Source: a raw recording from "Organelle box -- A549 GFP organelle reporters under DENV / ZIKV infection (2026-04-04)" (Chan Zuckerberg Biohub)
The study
Live A549 human lung adenocarcinoma cells, each well carrying one GFP-tagged organelle marker, were imaged in 3D on a spinning-disk confocal in uninfected, dengue-virus and Zika-virus wells.

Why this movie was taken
It is one of nine dengue fields from well C5 in the RPL36 set; Zika (C6) and uninfected (C4) have nine fields each, one well per condition. Nobody chose it for what it shows, so it may be uneventful. Left: GFP-RPL36, a ribosome marker, as a maximum projection that may not span the cells' whole depth, shown reduced in size, with gamma 0.7 and fixed contrast; the brightest parts can saturate. Right: label-free phase of the same field, one plane, reconstructed from brightfield. Scale 0.352 µm per pixel. There are only 5 frames, at 0, 6, 12, 18 and 24 h after the first; filming began a few hours after virus was added, and the dose is not given. No channel reports which cells are infected. Cells can move, divide or detach unseen between frames. Bleaching, drift and focus are uncorrected, and fields of one well may overlap and are not independent replicates.
Question the movie can be asked: over 24 h in the dengue-virus well, do the RPL36 signal and the cells' appearance in phase change or stay the same, and how does this compare with the Zika and uninfected wells?

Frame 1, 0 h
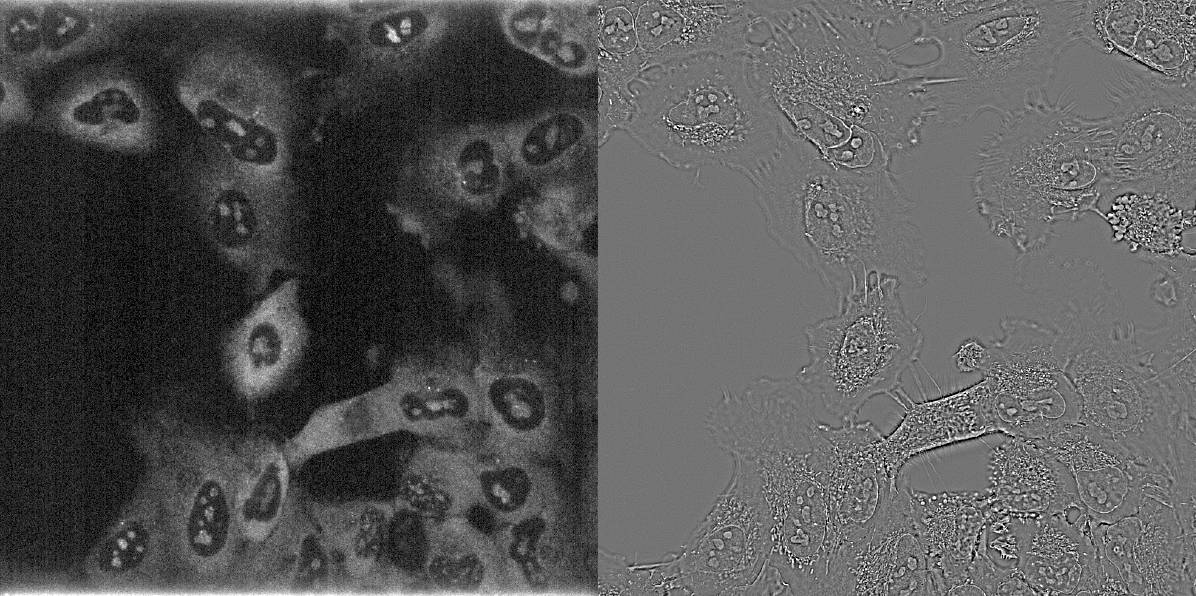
These A549 cells are making ribosomes and using them, and GFP-RPL36, a protein of the large (60S) subunit, marks both stages. In growing cells generally, RPL36 is made in the cytoplasm, imported into the nucleus and built into pre-60S particles in nucleoli, then exported to join translating ribosomes, many of them on the ER. Dengue has a plus-strand RNA genome that depends on these ribosomes: it is translated at the ER into one polyprotein, and the virus replicates in remodelled ER membrane. Other work reports that flaviviruses dampen host translation, so the experiment can ask whether the ribosome pool or its nucleolar source shifts.

At this first time point the pathway looks ordinary. RPL36 fills several distinct nucleoli per nucleus, is scarce in the nucleoplasm and spreads through the cytoplasm; phase shows the nucleoli as dense bodies. The compact cell in the close-up has much stronger cytoplasmic signal than its flatter neighbour, probably through greater thickness, higher expression or both. The cells form a patchy, unclosed layer with thin lamellae and fine fibres at free edges. One coarsely granular, contracted cell may be dying or poorly attached, but this early it cannot be assigned to dengue, and no marker shows who is infected.

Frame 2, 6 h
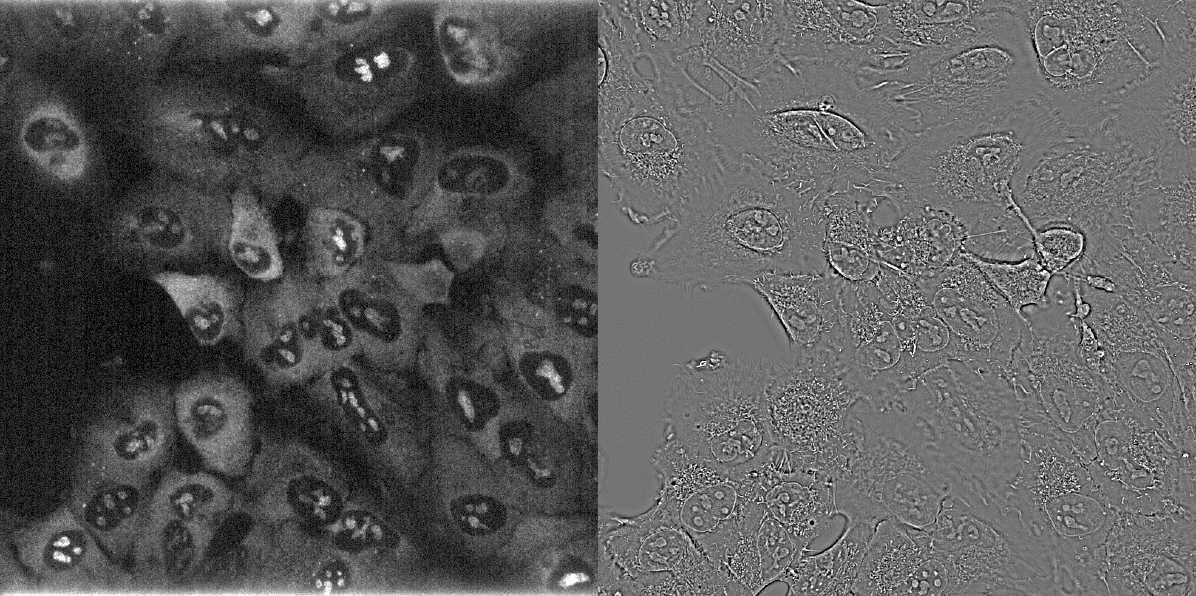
The cells now occupy much of the ground that was bare, cutting it from about a quarter of the field to about a twentieth and leaving the main cell-free gap along one side. Roughly half again as many nuclei are in view. A549 cells usually take about a day to double, so division alone is unlikely to explain this in 6 h; migration and spreading probably contribute most. Several cells in the upper part can be recognised, including two with paired nuclei. They lie about 9-25 µm from where they were, mostly in the same direction, so part of this could be a small field shift, but too small to account for the filling. The coarsely granular, contracted cell is no longer recognisable.

Ribosome production still looks intact: RPL36 remains concentrated in multiple or lobed nucleoli, excluded from most of the nucleoplasm and present in cytoplasm. Some nucleoli are very bright, but differences between cells prevent reading this as a rise. Compact cells again have the strongest cytoplasmic signal, consistent with thickness, though expression may differ too. In the centre, a small nucleus-like body with its own RPL36 focus sits between two larger nuclei, possibly a micronucleus from an earlier division error. One small, rounded cell on thin tethers may be retracting; nothing here identifies a dengue effect.

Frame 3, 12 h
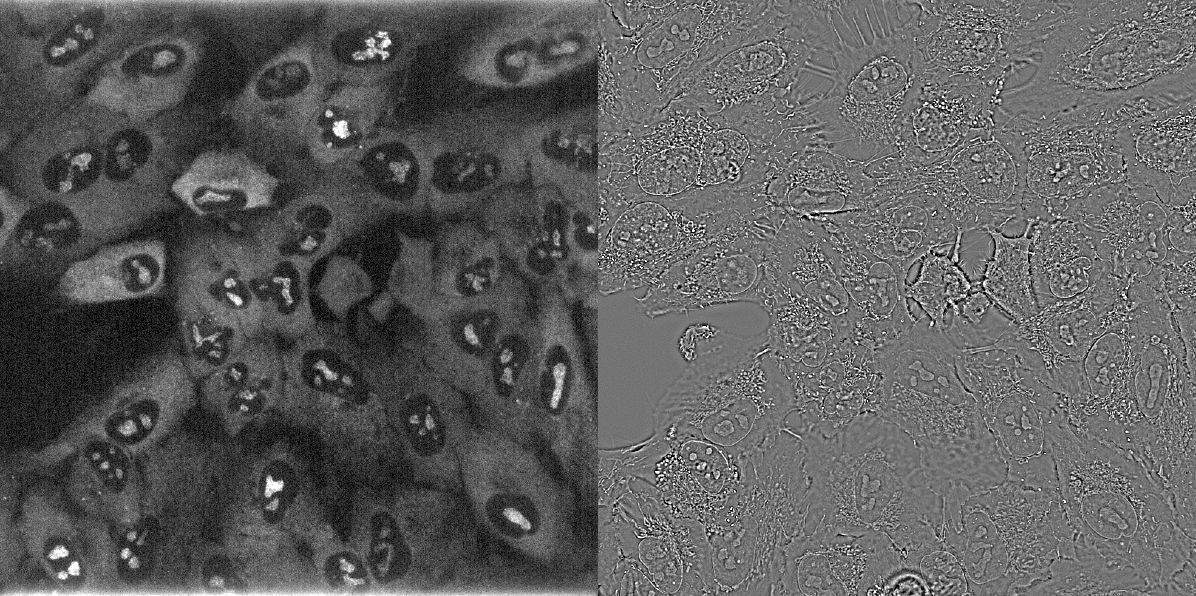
Ribosome production continues: RPL36 still concentrates in lobed, branched or multiple nucleoli, with dark nucleoplasm and a cytoplasmic pool. Blocking rRNA transcription makes nucleoli small, compact and round in other human cells (PMC9385865), which is not a general pattern here. Cytoplasmic signal looks slightly more even, probably as neighbours crowd together, but no clear rise or loss stands out.

The cells keep moving into bare ground. Two compact, RPL36-rich cells probably persist with new shapes, one now elongated toward the gap. The central micronucleus-like body also persists beside the same two nuclei, all shifted together by about a nuclear length, so this interval is mostly cell movement within one field. With no clear border between them, the nuclei may share one cytoplasm.

The small rounded cell and a contracted neighbour are probably the pair now edged by open spaces. Both show RPL36 but no clear nucleoli, suggesting retraction or injury, or nuclei outside the projection. Uninfected wells contain similar contracted cells, so nothing ties this to dengue. A separate refractile, rounded cell, about 16 µm across, has appeared at the field's edge. It is cut off and its RPL36 cannot be read there, so mitotic rounding and dying are both possible.

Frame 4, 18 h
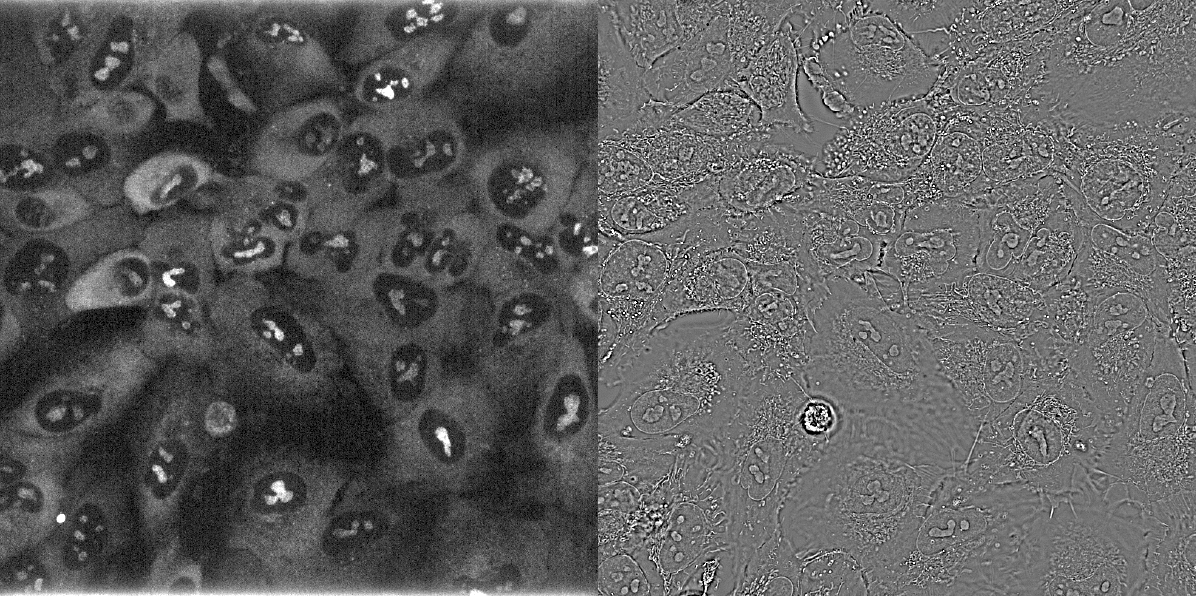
The cells have almost closed the large gap while ribosome production looks unchanged. Thin, RPL36-poor cytoplasm now covers most of it, leaving a sliver beside one compact cell. The two RPL36-rich compact cells persist, but one has moved toward the other, and an obliquely elongated nucleus has moved about 24 µm, most of its own length, so neighbours migrate at different rates. Nucleoli stay lobed or bar-shaped in dark nucleoplasm, and cytoplasmic RPL36 remains without a general loss, giving no sign of nucleolar shutdown. The weak signal in the centre probably reflects thin, spread cytoplasm, which phase shows as smooth.

The contracted pair has left its place, now occupied by other cells. Near the upper edge a retracted cell and a narrow strip of cytoplasm border a small new opening; one may belong to that pair, but six hours is too long to be sure. A newly seen sphere, about 12 µm wide and refractile, carries RPL36 without a distinct nucleus. It is small for a mitotic A549 cell, so it is more likely a dying cell or fragment, whether or not dengue is involved.

The micronucleus-bearing group can no longer be matched securely; likely candidates now lie across a border, weakening the shared-cytoplasm suggestion.

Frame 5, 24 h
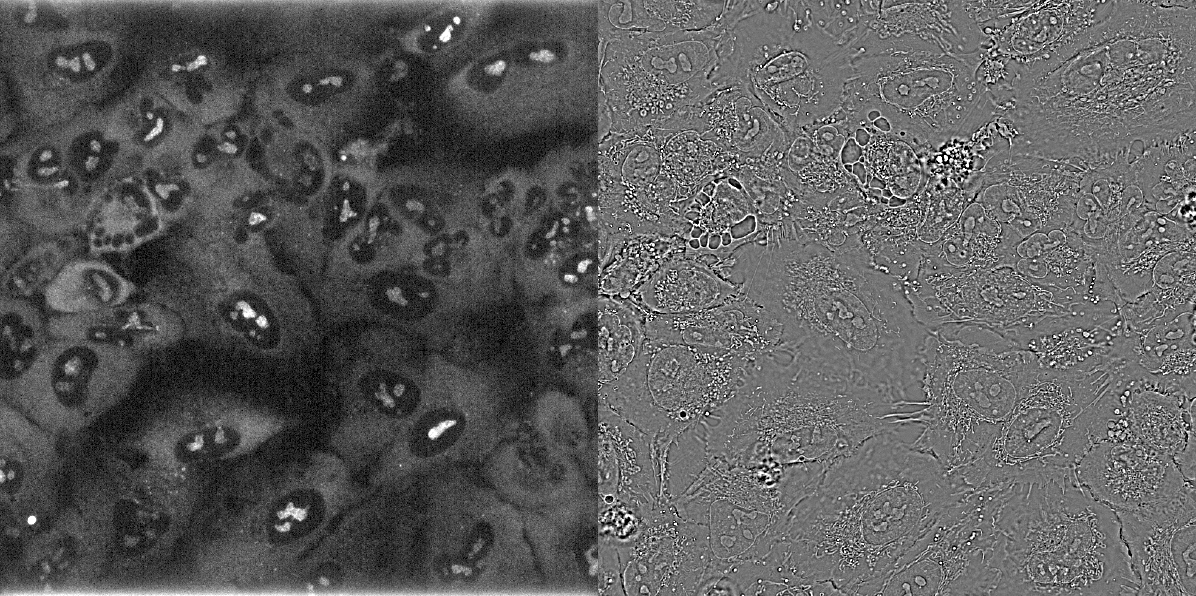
Two cells have become heavily vacuolated, an injury-like change not obvious six hours earlier. Rounded compartments, roughly 3-9 µm long, exclude RPL36 and have sharp edges in phase, so they are probably membrane-bound. In one they line the periphery, squeezing ribosome-rich cytoplasm into a rim and central mass; it may be one of the two RPL36-rich cells, of which only one is now clearly recognisable. In the other, ribosome-free spaces surround cytoplasm beside a displaced nucleus.

Swollen ER, endolysosomes or macropinosomes could all look like this. ER-derived vacuolation is reported in Zika-infected cells (PMC9555206), but a sphingolipid toxin alone can vacuolate A549 cells, with macropinosomes implicated (PMC9267113), so stress unrelated to infection is possible here. Next to the second cell lies a contracted, granular body with patchy RPL36, probably dying; at least three more refractile, granular bodies lie elsewhere, probably dying cells or fragments.

Most other cells keep lobed or bar-shaped nucleoli and cytoplasmic RPL36, so this field shows nucleolar ribosome assembly persisting with late, local damage. Neither of two uninfected fields shows such heavily vacuolated cells or granular bodies at this time, whereas another dengue field and two Zika fields do. That fits an effect of infection, but with one well per condition and no infection marker it cannot be assigned to these cells.

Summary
RPL36 is a protein of the large ribosomal subunit: it enters pre-60S particles in nucleoli, then works in cytoplasmic ribosomes. Dengue depends on those ribosomes to translate its genome at the ER, and represses host translation in A549 cells (PMC5225315), so GFP-RPL36 could reveal a disturbed host supply. At 0 h, a patchy A549 layer had RPL36-rich nucleoli, dark nucleoplasm and a cytoplasmic pool. By 6 h, cells had covered most of the bare ground, probably mainly through migration and spreading; a small field shift could add to this but not explain it. From 6 to 18 h, cells rearranged and almost closed the main gap. A rounded, refractile cell lay at the field's edge at 12 h, and a contracted pair seen then had left its place by 18 h. A 12 µm refractile sphere appeared at 18 h, probably a dying cell or fragment. At 24 h, two cells contained large ribosome-free vacuoles, and several granular bodies, probably dying cells or fragments, were present. Most other cells kept lobed or bar-shaped nucleoli and cytoplasmic RPL36, so localisation gives no sign of general nucleolar shutdown, though it does not measure ribosome output or translation.

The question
RPL36 largely stays the same; the cells' appearance changes. RPL36 keeps its nucleolar and cytoplasmic distribution in most cells at all five times. Field-wide signal rises with cell cover, but typical nucleolar brightness rises only about 8% over 24 h and cytoplasmic signal about 12%, with little saturation. The brightest nucleoli gain more, about a third. Two uninfected fields (C4) and two Zika fields (C6) show similarly small typical changes, and one uninfected field also gained bright nucleoli, so no dengue-specific RPL36 change is visible. In phase, the layer fills in, mostly between 0 and 12 h; it also fills in the Zika and uninfected fields, at different rates. Contracted cells without clear nucleoli also occur in uninfected fields. Late damage differs: at 24 h, heavily vacuolated cells and refractile granular bodies appear in this and another dengue field and in both Zika fields, but in neither uninfected field. This fits cytopathic effects of both viruses. It remains an association: one well per condition, few fields, unequal cell density and no infection marker leave dengue's contribution unproven.

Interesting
1. Two cells are heavily vacuolated at 24 h. The spaces exclude RPL36 and are sharply bounded, so I am confident of vacuolation but unsure of its cause; its presence in dengue and Zika but not two uninfected fields favours infection. Swollen ER, endolysosomes or macropinosomes are possible. ER and LAMP1 markers, dextran uptake and viral-antigen staining, with frequent imaging after 18 h, could separate them.

2. Some cells have strongly lobed nuclei or clusters of small nucleus-like bodies, several with RPL36 foci, including the central group at 6 and 12 h and others at 18 and 24 h. Division errors or micronuclei are plausible, and overlapping nuclei could mimic them; confidence is moderate. Similar clusters in uninfected fields mean dengue is not needed to produce them. DNA, lamin and centromere labels in 3D, with frequent tracking, would test this, and counts across all fields would show whether infection adds to the baseline.

3. A few compact cells keep high cytoplasmic RPL36, and two were probably followed from 6 to 18 h. Uninfected fields contain such cells too. Thickness or heritable reporter expression could explain it; confidence is low to moderate. Volume-normalised 3D intensity, a cytosolic reference dye and endogenous RPL36 or rRNA staining could decide.

